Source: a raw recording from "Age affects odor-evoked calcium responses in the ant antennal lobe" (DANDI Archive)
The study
The authors image calcium in the antennal lobe of living clonal raider ants (Ooceraea biroi) given general odorants, alarm pheromones or paraffin oil solvent, to ask whether odour coding differs between young, nurse-like ants (about two weeks old) and older, forager-like ants (about two months old).

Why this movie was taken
It is one of many recordings across ages, odours and two concentrations (3% and 48%), not chosen for what it shows. A 61-day-old worker receives 48% propionic acid, a general odorant, triggered from 2.4 to 7.4 s. GCaMP6s reports calcium in Orco-positive olfactory sensory axons in the glomeruli. Right antennal lobe; up is lateral, right anterior. Top row: mean of 4 planes, 25-70 µm deep; bottom: mean of 4 planes, 85-130 µm. Left: fluorescence, contrast set separately per row. Right: dF/F against the first 3 volumes (dark grey none, brighter a rise, black a fall). Two-photon, 40 volumes 1.21 s apart, 0-47.18 s; 0.385 µm per pixel. Only 8 of 33 planes are used, so other glomeruli are missed. Planes are aligned in x and y only: depth shifts can cause flicker or lobe-wide mottling, and bleaching slow dimming.

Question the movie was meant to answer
Does fluorescence in the antennal lobe change around the odour stimulus, and if so where, when and in which direction, and could motion or bleaching explain it?

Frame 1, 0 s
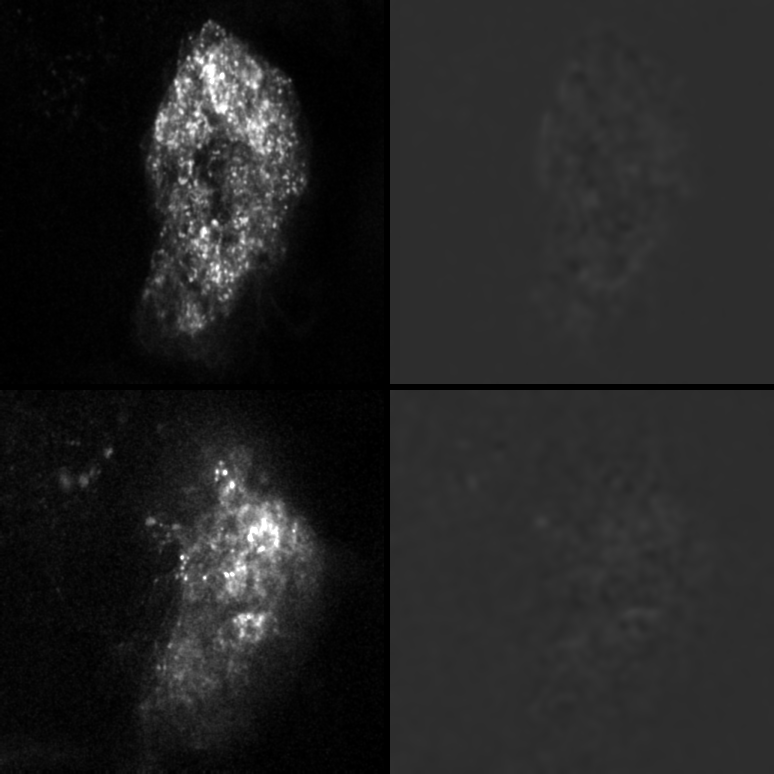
The sensory axons of this ant's antennal lobe are at rest, with the odour not due until 2.4 s. Olfactory sensory neurons in the antenna express an odorant receptor together with its co-receptor Orco. Their axons enter the lobe and sort into glomeruli, where they synapse onto projection neurons and local interneurons. In insects generally, neurons sharing a receptor converge on the same glomerulus, so an odour's identity becomes a spatial pattern of activity.

When odour opens the receptor channels, spikes reach the axon terminals and calcium enters there. GCaMP6s therefore reports sensory input, not the lobe's output, and its slow decay will outlast brief firing. Propionic acid is an interesting test because, in other insects, many acids are detected largely by ionotropic receptors that do not need Orco; a sparse response is plausible here.

Resting GCaMP6s already outlines the axons: dense, granular terminals fill the shallower lobe around a dimmer core, while deeper down a few anterior glomerulus-like patches stand out from hazier neuropil. This brightness reflects indicator level, axon density and depth as well as calcium. The dF/F is nearly flat, as expected since this volume belongs to its own baseline; the faint mottling and edge arcs probably reflect noise or slight movement.

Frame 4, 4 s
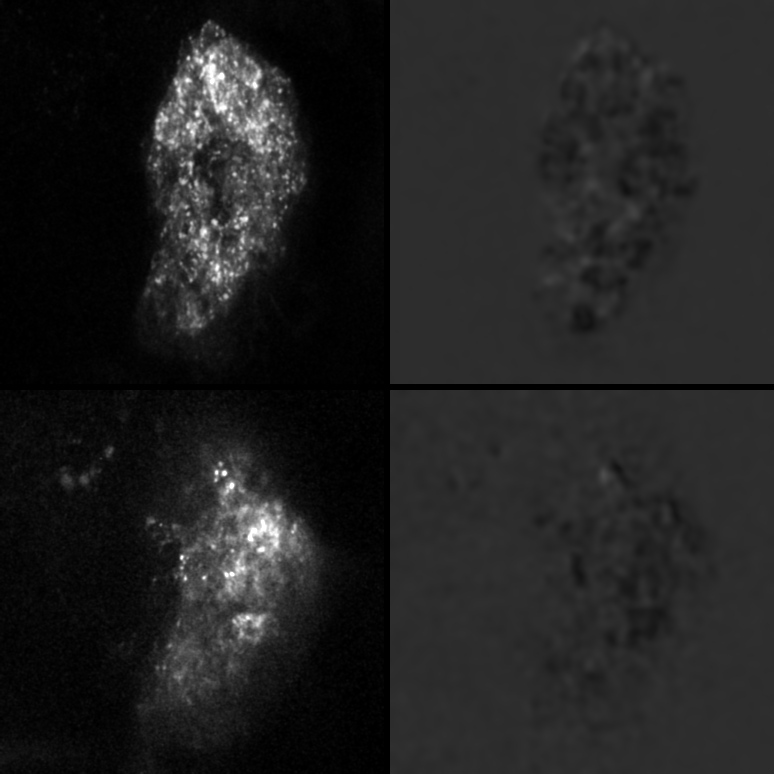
Just over a second after the odour trigger, the lobe's sensory axons show patchy GCaMP6s changes, mostly falls, with no glomerulus-wide rise. The shallow lobe was already dimming before odour could arrive, by about 2% per volume from the first volume on, and keeps that pace here, so bleaching or another slow loss contributes. Against it, the unevenness is new. Darkening is most distinct in a compact, glomerulus-sized patch at the medial end, about 13% below baseline, where resting fluorescence also dims; weaker falls appear in the deeper anterior neuropil, and small bright patches lie among the dark ones.

If neural, the falls would mean less calcium in terminals that were active at rest. The acid could be suppressing spontaneous firing of Orco neurons at the antenna, as some odours do in flies, where glomerular calcium falls too (PMC5676773), or local interneurons could be inhibiting their terminals, as GABA does in other insects.

Movement is a serious rival: a flinch at strong acid could shift the lobe in depth. Fine mottling in both directions is what displacement would give, the grain of the shallow axons changes slightly, and a bright-dark pair at the deep lateral tip looks like displacement. Whether the same patches stay dark will help decide.

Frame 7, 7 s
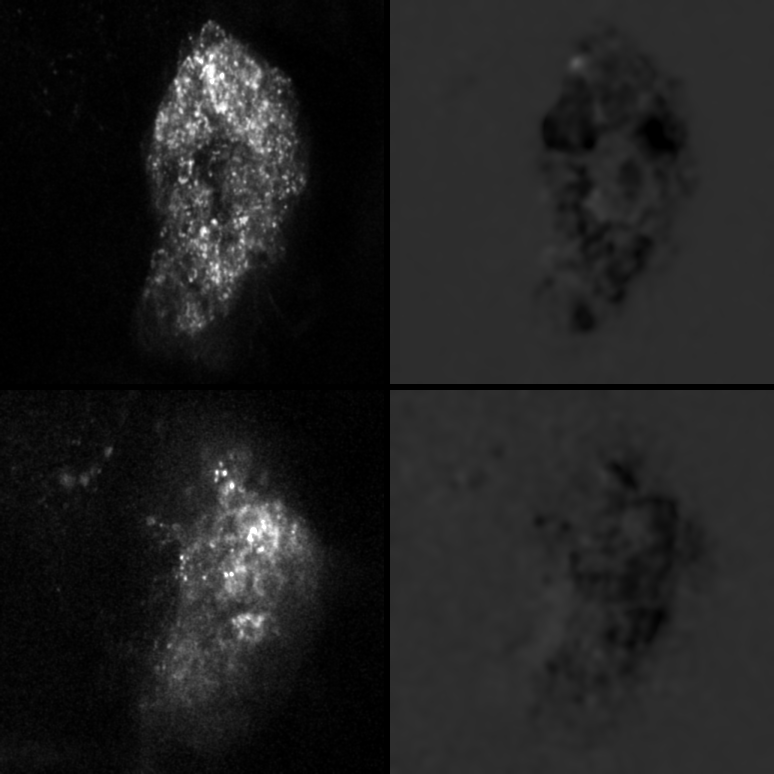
While the acid is still being delivered, calcium is probably falling in particular groups of Orco axon terminals. In the shallow lobe, two compact territories in the lateral half, one at the posterior edge and one at the anterior edge, darken steadily from about 5 s; the anterior is now about 26% below baseline and the posterior about 14%. Their sharp borders suggest glomeruli or small clusters of them, and resting axon fluorescence dims there too. The lobe as a whole has dimmed by roughly a tenth, part of it before odour, so only the excess in these territories is specific. The core is largely spared.

The gradual deepening fits terminals that have stopped firing or are being inhibited, with their calcium clearing and GCaMP6s slowly releasing it. The movie cannot separate suppression at the antenna from inhibition within the lobe. A sustained depth shift could still contribute, especially to the broader anterior fall deeper down.

One opposite change is abrupt. Near the shallow lateral tip a pair of fine axon segments brightens by about a third in this single volume while most neighbouring terminals keep their appearance. Its onset falls within the odour, so it could be an axon taking up calcium; a small local shift that brings a looping axon into the section would look the same.

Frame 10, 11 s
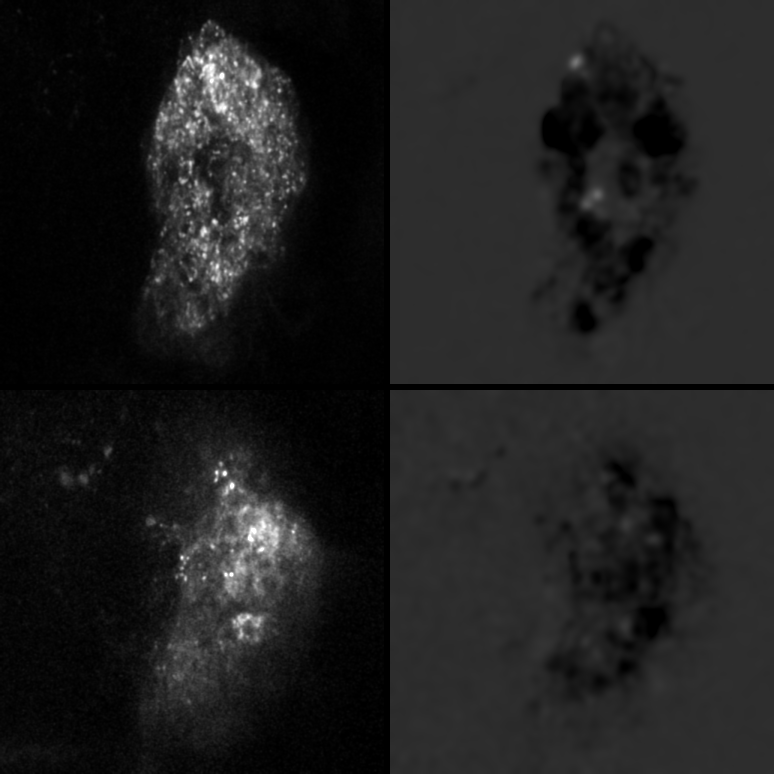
The Orco axon terminals keep losing calcium signal after odour delivery ends at 7.4 s. The two lateral shallow territories deepen with nearly fixed borders, the anterior to nearly 40% below baseline and the posterior to about a quarter, and the small medial patch darkens steadily too, making my movement reading of it less likely. Deeper down, a compact anterior patch also falls, by about a third.

GCaMP6s decay alone should level off sooner, so suppression probably continues. Acid lingering in the tubing or antennal sensilla could hold these neurons silent, or slow inhibition could act on their terminals. The shallow anterior territory dims as a whole while the small terminals around it stay in place, which a calcium fall explains more easily than tissue moving. Bleaching should not select such sharply bounded territories, but gradual drift in depth still could contribute.

Two rises now persist. The axon segments near the lateral tip, which lit up at 7 s while odour was still on, are about half again as bright as at rest, and a weaker rise beside the shallow core has grown to about 20% since 7-8 s. Excitation or release from inhibition is possible, but both rises come with a change in local fine structure, so drift bringing brighter axons into these planes is equally possible.

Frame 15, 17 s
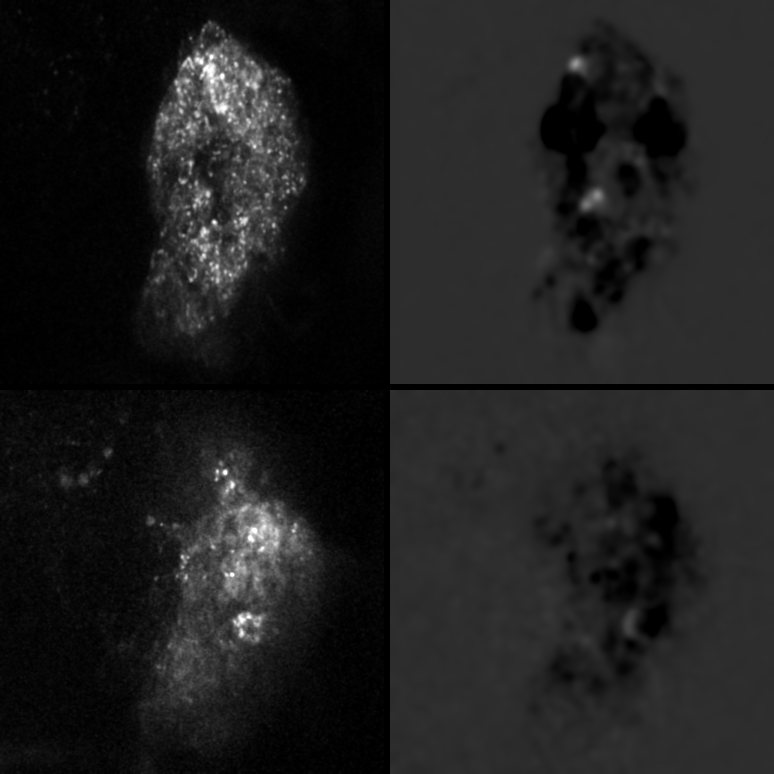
The main shallow territories of Orco axon terminals stay low in calcium nearly 10 s after the acid stopped. The posterior lateral one, two lobes at 11 s, has filled into a single block about 30% below baseline; its anterior counterpart is slightly larger and stands at about 45% below. Both change little after 15 s. This looks like an approach to a plateau, probably with terminals still silenced or inhibited, as GCaMP6s decay alone should be over. The medial patch is also some 40% down, so several separate groups share the effect.

Deeper down the neural reading is weaker. The broad falls wax and wane together between volumes. At about 16 s the bright anterior glomerulus gains a bright crescent beside its dark anterior edge, in the same single volume in which the deep lateral tip steps up. That coincidence suggests displacement, so the deep anterior fall I described at 11 s may be largely motion. The same drift could feed the shallow territories too.

The rise near the lateral tip keeps growing, to about 80% above baseline, and the one beside the core reaches about a third. The tip rise began within the odour but is still increasing long after it, which is slow for excitation by a five-second pulse.

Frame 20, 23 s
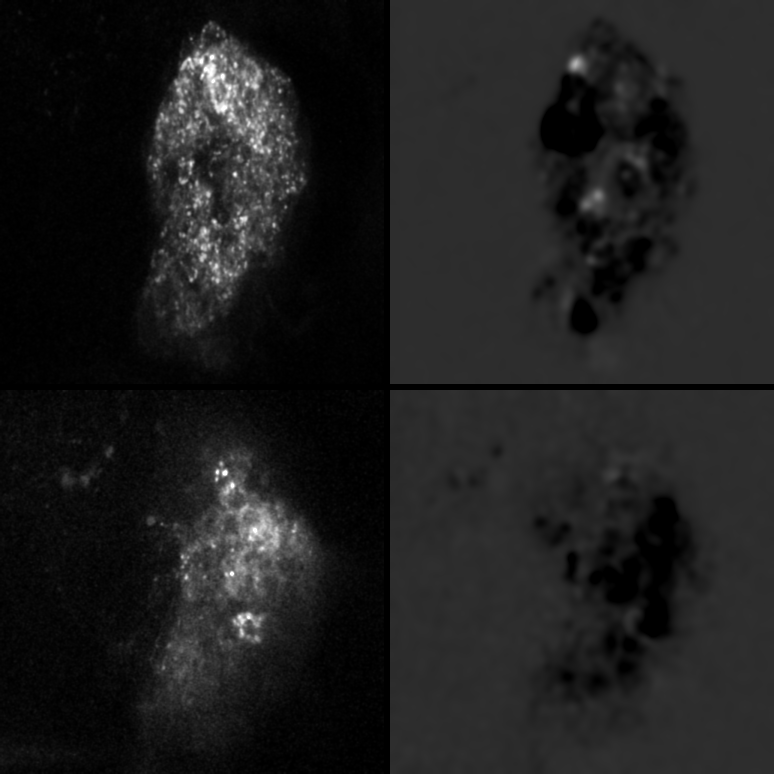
The two lateral shallow territories of Orco axon terminals now part ways. The posterior block stays about a third below baseline and becomes more uniform. The anterior one has been regaining signal since about 19 s, from 45% to 30% below baseline, and over the last two volumes its outline breaks up as small areas return. My plateau reading at 17 s therefore holds only for the posterior block. The return is steady over several volumes and fills the same terminals that dimmed, as expected if suppression is lifting from them, although it is far from complete.

The medial patch instead continues down, to about half its resting signal, so terminals in different glomeruli are not following one time course.

The deep lobe mostly darkens: separate anterior falls merge into a band along the margin, and an inner patch deepens, while the lateral tip shifts from slightly low to faintly raised. New suppression starting more than 10 s after the acid stopped would be odd, so slow depth drift is probably the larger cause here. The bright anterior glomerulus supports this: its dim centre was there at rest, but the ring around it is sharper than early in the recording. In other insects sensory terminals often line the glomerular rim, so a section cut nearer its middle would look like this.

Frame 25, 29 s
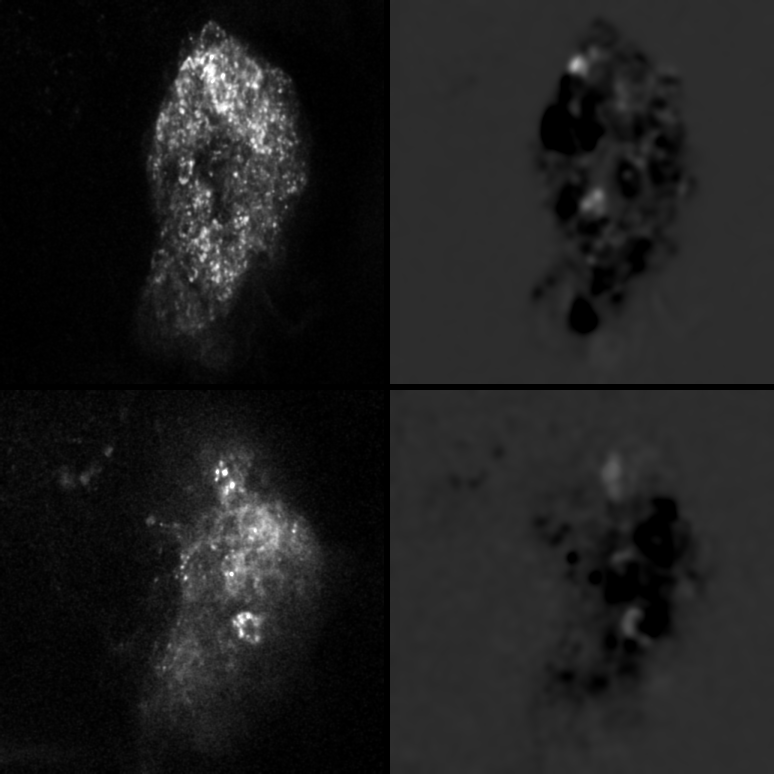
Orco axon terminals in the shallow anterior territory continue toward baseline, now only about 16% down: what was a solid fall is now scattered fragments. This strengthens the recovery I noted at 23 s. The brightening fills the same compact terminal field that had dimmed, while its neighbours barely move, so terminals regaining spontaneous firing as suppression lifts is the simpler reading, although drift restoring these axons to the planes is not excluded.

The posterior block, still about 30% down, and the small medial patch, at half its resting signal, stay low more than 20 s after the acid stopped. A lighter cleft now partly divides the block, perhaps two neighbouring glomeruli recovering unevenly. A smaller fall beside the posterior core has become more compact and slightly deeper instead, so release is not general.

Deeper down, displacement remains the better explanation. The lateral tip brightens in an unsteady way, and the crescent on the ring-like glomerulus strengthens while its anterior neighbour stays dark. Such paired changes, long after the odour, do not establish late excitation. Simple bleaching cannot produce the shallow returns.

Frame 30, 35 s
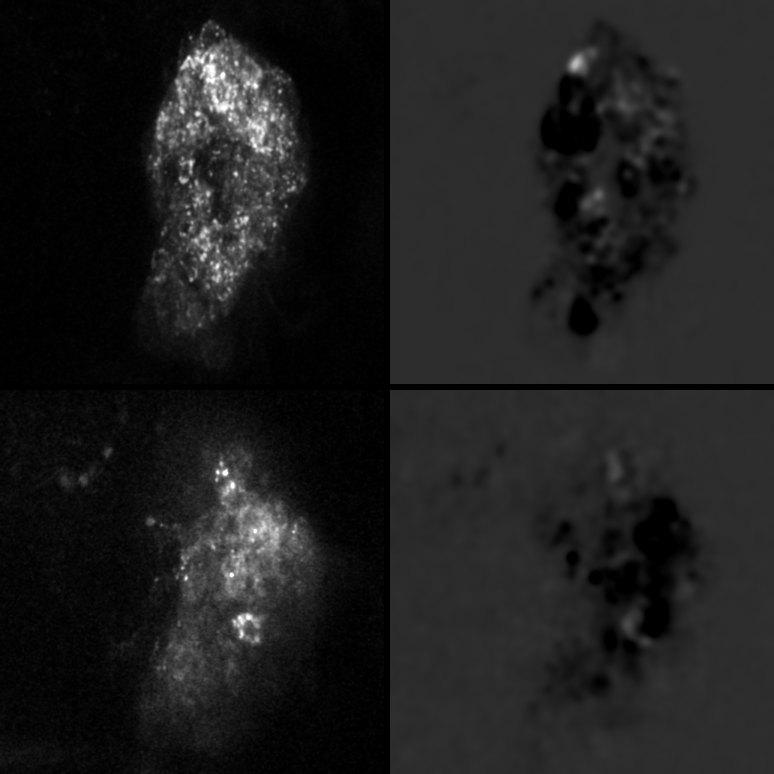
Orco axon terminals in the shallow lobe now differ sharply in state. The anterior territory is within a few percent of baseline, with faint rises among its remaining fragments, so the recovery under way since about 19 s is nearly complete. The posterior block (about 29% down) and the small medial patch (about half) remain low almost 28 s after the acid stopped. The block lightens at 34 s and is dark again at 35 s, a one-volume swing that suits displacement better than a calcium change.

The patch beside the posterior core is not merely low but still deepening, to about 40% down. A fall that keeps growing this long after the odour is hard to explain by suppression and points to drift. Lows that merely persist would need lingering acid or lasting inhibition, but axons displaced out of these planes would also stay low, and fixed borders alone cannot exclude that.

Deeper down, the inner fall breaks up and the lateral tip's rise weakens from its peak at about 33 s, while the anterior block and the ring-like glomerulus's crescent persist. The axon segments near the shallow lateral tip are now about twice their resting brightness, far outlasting the odour; their cause remains unresolved.

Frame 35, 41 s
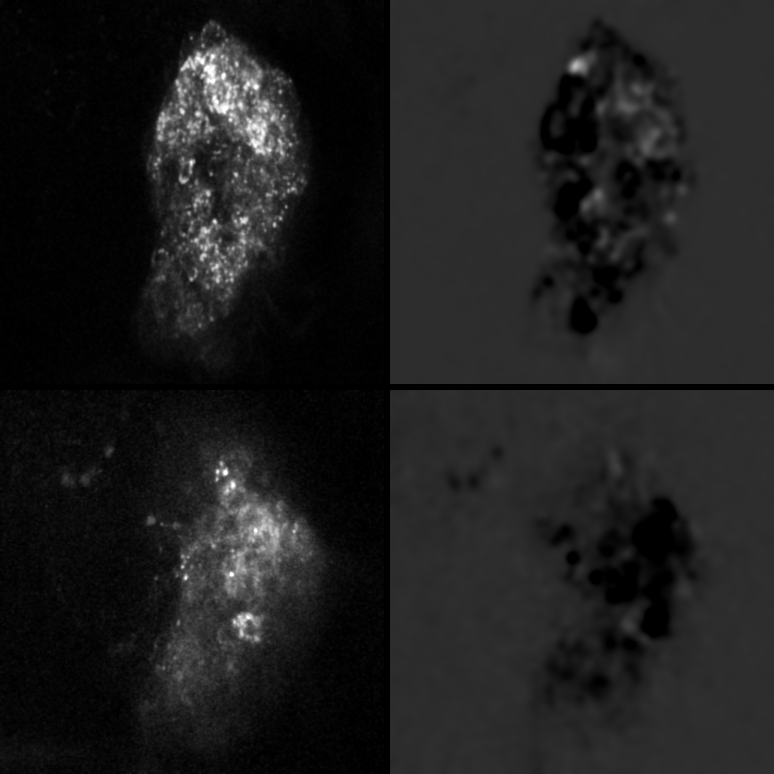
Orco axon terminals in the anterior territory have now passed their resting level, about 34 s after the acid stopped. GCaMP6s there rises weakly and diffusely above baseline, gaining strength from about 39 s, and the brightest part is the same terminal field that had fallen most. Rebound firing after suppression could overshoot like this, but a rebound this late would be unusual. Drift remains possible: mottling sharpens across the lobe in the final volume.

The posterior block and the small medial patch stay low with nearly fixed outlines. The block's interior has been lighter since about 36 s, with a clear cleft in the last volume, although its average signal has hardly risen. The patch beside the posterior core deepens further, to nearly half its resting signal, just as the adjacent rise fades, a bright-dark pair that suits displacement.

Deeper down, the crescent on the ring-like glomerulus fades and weak falls spread through medial neuropil, whereas the anterior block persists. Isolated axon spots outside the lobe also darken slightly, so bleaching or drift may add to these late, diffuse falls, though bleaching cannot explain the anterior return.

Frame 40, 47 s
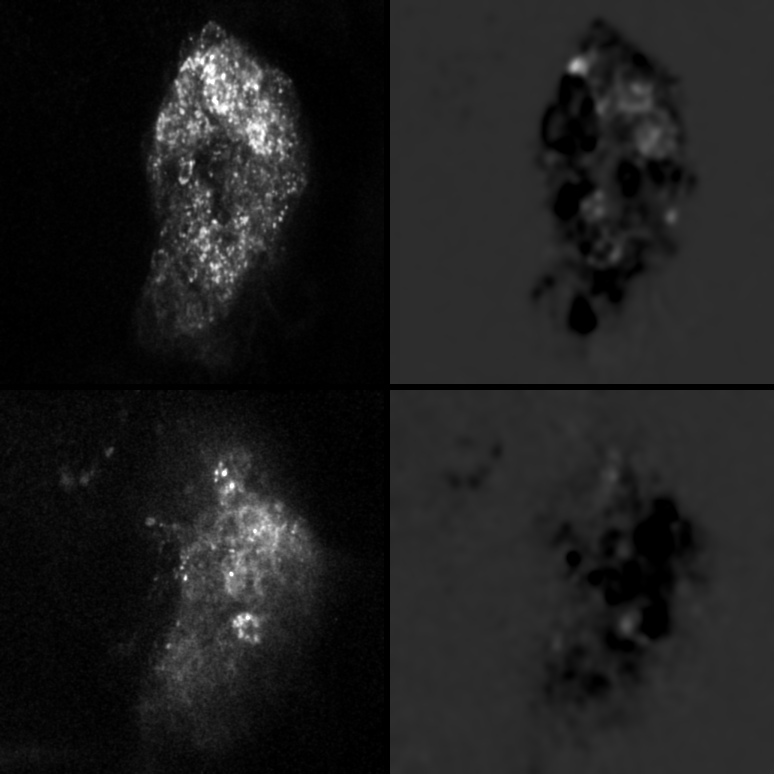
Orco axon terminals end the recording without returning to their starting state, almost 40 s after the acid stopped. The small medial patch and the now compact patch beside the posterior core are both at about half their resting signal. The posterior block keeps a lighter interior and its average fall has eased from a third to a quarter. Its terminals may be partly recovering, but a dark rim around a lighter centre could also come from a shifted section.

The weak anterior rises sharpen into glomerulus-sized rings and patches. The clearest lies in the field that fell most earlier, now up to 20% above baseline within its old outline, so late rebound and a slightly different section are both plausible. Deeper medial falls fade again, which bleaching cannot do, while the anterior block persists.

Overall, no whole glomerulus is clearly excited by the acid. The largest rise, in fine axon segments near the lateral tip, stepped up at 7 s and never declined, so it may be an axon moving into view. The early, sharply bounded shallow falls, with anterior recovery, are the best candidates for suppression. They also appear in a second propionic acid recording of this ant but not in one with ethanol. Odour-triggered brain movement could repeat as well, and slow depth drift probably shapes much of the later pattern.

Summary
Olfactory sensory neurons send Orco-positive axons from the antenna into lobe glomeruli, where firing admits calcium and GCaMP6s reports sensory input. At rest (0 s) the terminals were already bright, and the shallow lobe was dimming by about 2% per volume before odour arrived. No whole glomerulus rose clearly with the acid (2.4-7.4 s). Signal instead fell in patches, and by 7 s two bounded territories in the shallow lateral lobe, one posterior and one anterior, had darkened most. The anterior reached about 45% below baseline by 15-17 s and the posterior about a third by 23 s, well after delivery ended.

Their courses then separated. The anterior territory recovered from about 19 s, was near baseline at 35 s and 10-20% above it at 47 s. The posterior block eased only to a quarter below baseline, and a small medial patch stayed at half its resting signal. This suits reduced tonic firing or inhibition of some terminals, with uneven release. In the deeper lobe, anterior falls merged and one ring-like glomerulus gained a crescent in a single volume at 16 s, probably largely through depth drift.

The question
Partly answered. Fluorescence changes around the odour, and early changes are mainly falls. Bounded falls emerge at about 5 s, are localised in the shallow lateral lobe at 7 s, and outlast the acid by up to 40 s in the posterior block. One rise is large: fine axon segments near the lateral tip step up by a third at 7 s and double by 23 s, but they never decline and may have moved into view. Bleaching probably feeds the general dimming, yet it explains neither the sharp borders nor the anterior return (19-47 s). A second propionic acid recording of this ant repeats the two lateral falls, the anterior recovery and the medial fall; with ethanol its lobe only dims slowly and broadly. That links the early pattern to the acid stimulus. Motion is not excluded, because odour-triggered brain movement could also repeat, and fine structure drifts throughout. The lasting posterior low is weak evidence alone, since that area also ended about a quarter down with ethanol. No solvent recording of this ant was compared.

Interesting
1. The anterior territory falls, recovers within the same outline and ends above baseline, while the posterior block stays low. Glomeruli may differ in how long suppression lasts, with late rebound in some. Confidence is moderate for the anterior fall and recovery, which recur in the second recording while neighbouring axons stay in place, and low for the rebound. Acid and solvent trials with three-dimensional registration would test it.

2. Falls below a bright resting level suggest that some Orco axons carry tonic calcium that the acid reduces. In flies, odours can lower the basal firing of sensory neurons and the calcium in their glomeruli (PMC5676773). Confidence is moderate. Recording sensilla would test for suppressed firing at the antenna; blocking GABA receptors in the lobe would test for presynaptic inhibition. A calcium-insensitive reporter in the same axons would expose motion.

3. One deep glomerulus shows terminals around a dim centre, already visible at rest and sharper from about 17 s. Sensory axons may occupy its rim, leaving the core to other neurites. I am fairly sure of the ring in these sections, but not of its three-dimensional form. A fine depth stack with projection-neuron and synaptic labels would show it.

